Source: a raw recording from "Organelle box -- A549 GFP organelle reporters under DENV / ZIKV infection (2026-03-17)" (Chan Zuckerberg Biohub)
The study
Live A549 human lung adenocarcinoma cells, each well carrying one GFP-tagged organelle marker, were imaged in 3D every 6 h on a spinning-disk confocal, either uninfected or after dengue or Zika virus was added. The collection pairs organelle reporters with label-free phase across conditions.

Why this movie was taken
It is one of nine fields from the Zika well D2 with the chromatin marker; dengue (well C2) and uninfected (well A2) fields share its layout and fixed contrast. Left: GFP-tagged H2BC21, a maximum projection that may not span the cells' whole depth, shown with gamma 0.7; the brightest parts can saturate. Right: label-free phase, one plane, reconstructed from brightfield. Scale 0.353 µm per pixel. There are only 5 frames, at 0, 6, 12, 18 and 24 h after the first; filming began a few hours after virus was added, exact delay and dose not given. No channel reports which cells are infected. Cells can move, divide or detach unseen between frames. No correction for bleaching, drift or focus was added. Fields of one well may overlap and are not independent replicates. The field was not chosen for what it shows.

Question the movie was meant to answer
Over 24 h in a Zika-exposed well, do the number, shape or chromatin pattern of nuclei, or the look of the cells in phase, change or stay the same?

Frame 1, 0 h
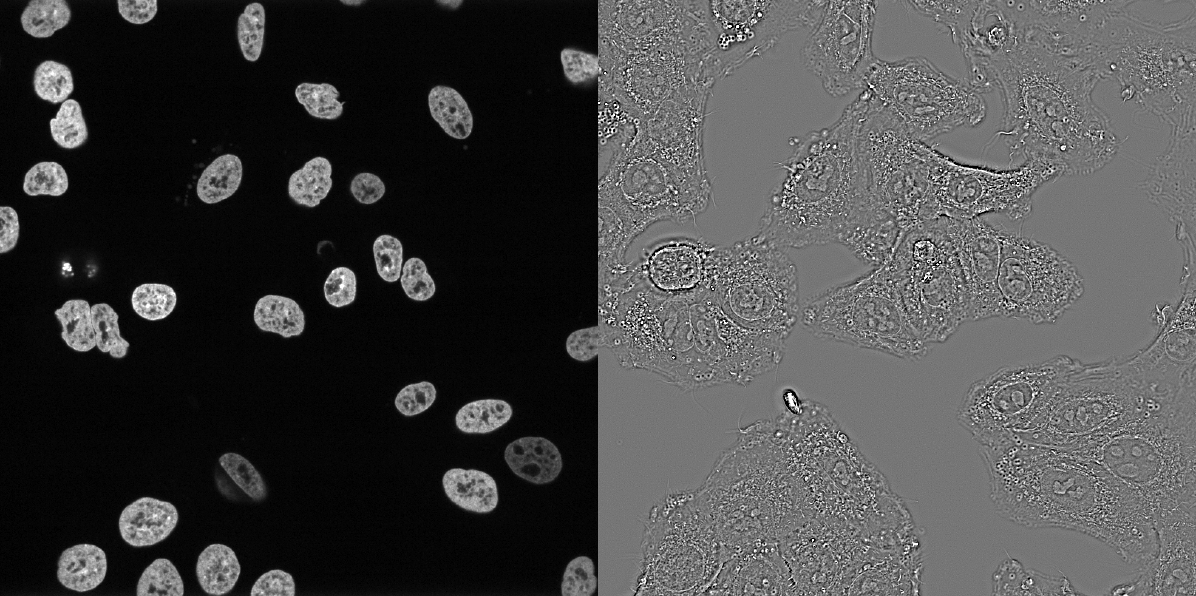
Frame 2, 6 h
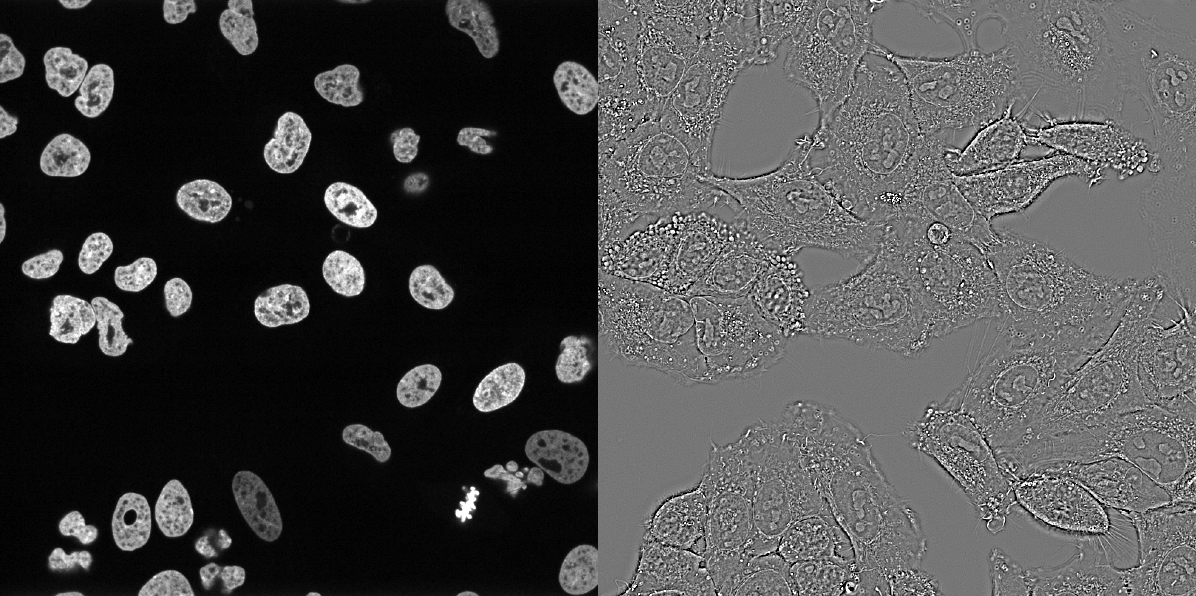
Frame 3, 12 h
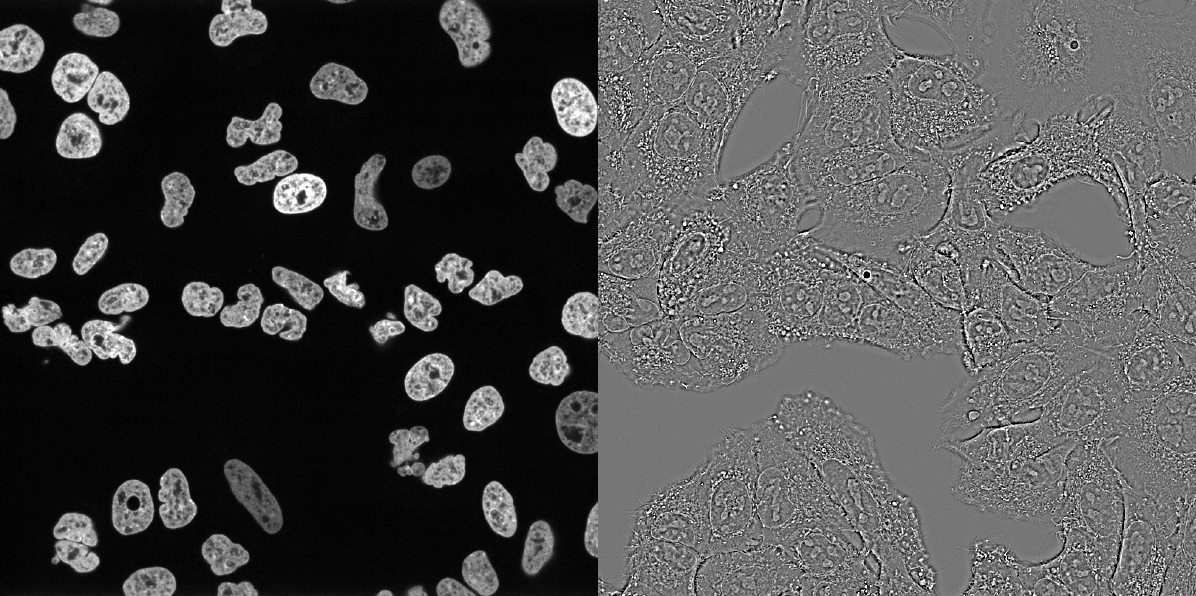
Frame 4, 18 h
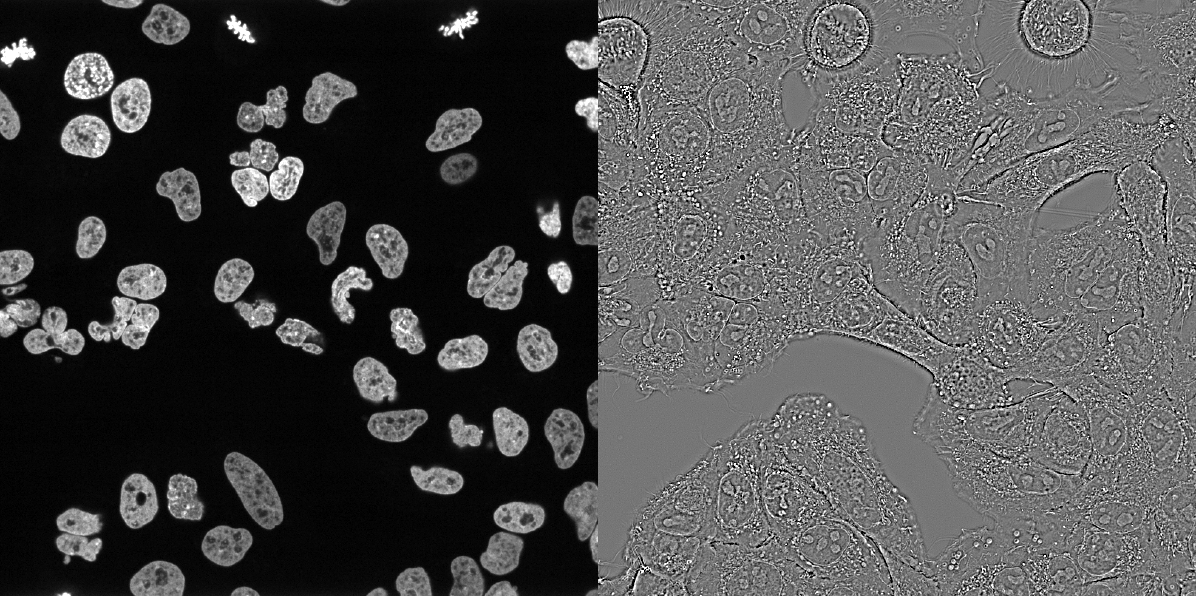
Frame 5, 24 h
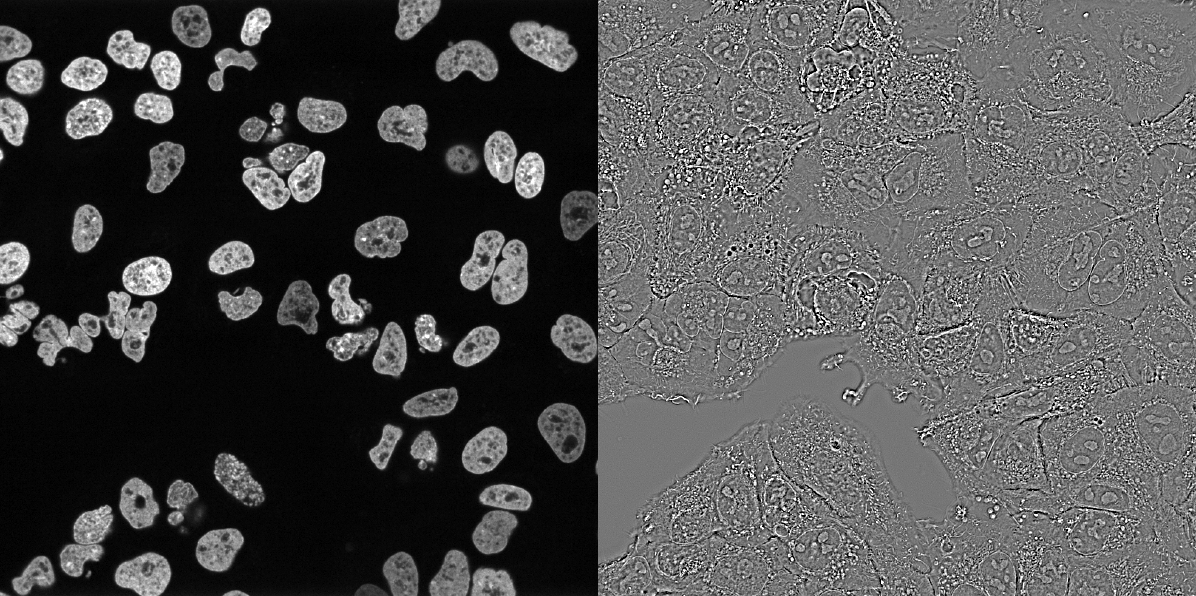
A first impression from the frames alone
Lobes radiate around a common centre and persist with nucleoli for at least 12 h. The pair is compact at 0 and 6 h, one nucleus bearing a bud. From 12 h the site holds chains of lobes. At 18 h three lobes meet at a point, and at 24 h a similar petal arrangement is still there, in flat, attached cells with a granular cytoplasmic mass beside the lobes. The radial layout suggests a focus such as a centrosome and microtubule aster, or a perinuclear viral or ER compartment, rather than random collapse. A multipolar mitosis or slippage that left several joined micronuclei could also produce it. The early bud shows that one nucleus was irregular before the strong lobing.

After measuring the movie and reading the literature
Lobed nucleus beside a grainy cytoplasmic patch
In one cell of a Zika-exposed well the nucleus appeared lobed by 12 h and stayed lobed to 24 h beside a grainy patch of cytoplasm, but the lobes met at a nucleolus rather than at an outside focus, and neither the cause nor any role of the virus could be tested.

What cannot be tested comes first. Nothing here labels virus, ER, microtubules or centrosomes, the images are projections, and no frame exists between 6 and 12 h. Cause and mechanism are therefore open, and the claim concerns one cell.

Two compact nuclei, one with a bud, sit on the left island at 0 and 6 h. By 12 h one site holds a chain of lobes, at 18 h a trefoil, and at 24 h a petal group, in flat cells with nucleoli. It is lobed in 3 of 3 frames, clearly radial in 1 of 3. Two of the three lobes at 18 h are well joined, by chromatin (142 against 152-154) and a nucleolus crossing into the junction; the right lobe is less certain (84 against 135). Maximum projection could make lobes at different heights look joined, and gamma weakens intensity as a DNA measure. No matched control with separate nuclei was measured.

The nucleolus corrects the first reader: it fills the place where the lobes meet. The granular cytoplasm lies to one side. At 24 h the lower edge is an arc centred in it; at 18 h the fit failed. The mass is no grainier than much of the cytoplasm.

A bad mitotic exit is my leading account, at 40%. A speck and another lobed body appear in the same gap, and two lobed sister-like pairs appear nearby at 6 h. Evidence against is real: no mitosis was seen, projected GFP did not halve (1017, then 678 + 800), two of four apparent divisions in the field were followed by smooth nuclei, and one of the two lobed pairs later rounded. Specks also occur in uninfected cells.

Moulding by a Zika compartment (25%) has precedent: such compartments hold the centrosome and bend nuclei into a bean shape (PMC8699624), and cluster at the organising centre in A549 (PMC13288479). But concavities were not grainier in any condition, in a test that also missed the trefoil. Ordinary A549 dysmorphia (25%) is supported by bent nuclei in all wells and by vimentin-driven lobulation without virus (PMC11647624).

Strong lobing recurs by eye in 1 of 2 other Zika fields and 0 of 3 dengue or uninfected fields, but counts of irregular nuclei overlap between conditions. One well each cannot establish a Zika effect. What is left as new is a single live example of several lobes lasting 12 h. Filming through 6-12 h with centrosome, ER and viral labels would separate the accounts.

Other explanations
(a) Interphase moulding by a perinuclear Zika/ER compartment at the centrosome, about 25%. For: mass against the concave edge at 24 h; published viroplasms bend nuclei (PMC8699624). Against: lobes meet at a nucleolus; mass granularity ordinary; concavities not grainier than the rest of the rim: median ratio 1.05 (n 20), 0.91 (30), 1.04 (14) in Zika, 1.06 (17) dengue, 1.08 (16) and 1.03 (4) uninfected; ratios above 1.3 in about 3/20, 5/30, 1/14, 0/17, 2/16, 0/4. The trefoil itself scored 0.89, so the test missed the visible case: not support, and not a valid negative.
(b) Ordinary A549 dysmorphia (vimentin, crowding, instability), about 25%. For: irregular at 0 h; bent nuclei in every condition. Solidity <0.85: Zika 24/150, 19/168, 10/157; dengue 16/163; uninfected 9/125, 7/72; these pool frames, include mitotic and touching nuclei, and do not separate conditions (one Zika field is below dengue and near uninfected). Solidity <0.90 at 24 h: Zika 11/41, 12/54, 2/46; dengue 6/47; uninfected 4/35, 5/34. Against: so many lobes in one nucleus was not seen in the two uninfected fields, which are few and partly out of focus.
(c) Touching or overlapping nuclei made to look joined by projection, about 10%. For: weak right-lobe saddle, no matched control. Against: nucleolus crossing, phase outlines, three frames.

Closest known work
Nearest: PMC8699624 (opened, passages read): Zika viroplasm in SNB19 cells, toroidal or spherical, beside the nucleus, centrosome at its core, nucleus 'typically distorted into a concave bean-like shape'; DENV-2 forms similar viroplasms. It also says the few mitoses seen looked normal, against a virus-caused mitotic route. Same: nucleus curved beside a mass after Zika. Differs: fixed, labelled, other cell line, bean shape. Left as new: one live example with several lobes lasting 12 h, mass unidentified.
PMC13517270 (opened, passages): NS3 alone makes a similar compartment with centrosome and microtubule cage.
PMC13288479 (opened, passages): in A549, Zika/WNV replication vesicles cluster at the MTOC in a vimentin-caged body; no nuclear lobing in passages read.
PMC5303270 (opened, passages): Zika and dengue cause extra centriolar foci and multipolar spindles in HeLa; not seen as multipolar in RPE-1.
PMC11647624 (opened, passages): vimentin gathers in nuclear concavities and drives lobulated nuclei in MDA-MB-231 and, after TGFβ, A549, without virus; nocodazole had no effect in MDA-MB-231.
Abstract only: PMC4350100, PMC7072206, mitotic-exit microtubule faults give abnormal nuclei; PMC13761373, blebs form within 12 h of mitosis; PMC5180086, abnormal mitosis in Zika-infected progenitors.

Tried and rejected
Fixed threshold merged touching nuclei. Manual-marker watershed mis-split the right-hand bodies at 0 and 24 h; those integrals are not used. Right-hand cell 895 at 12 h then 556 + 583 at 18 h (sum above the mother, split manual): ambiguous. Solidity fractions do not show a Zika effect. Concavity-granularity test failed its own visible case. Circle fit at 18 h failed. Speck counts: no Zika excess. Not run: saddle control on nuclei known to be separate; blind scoring of lobes.

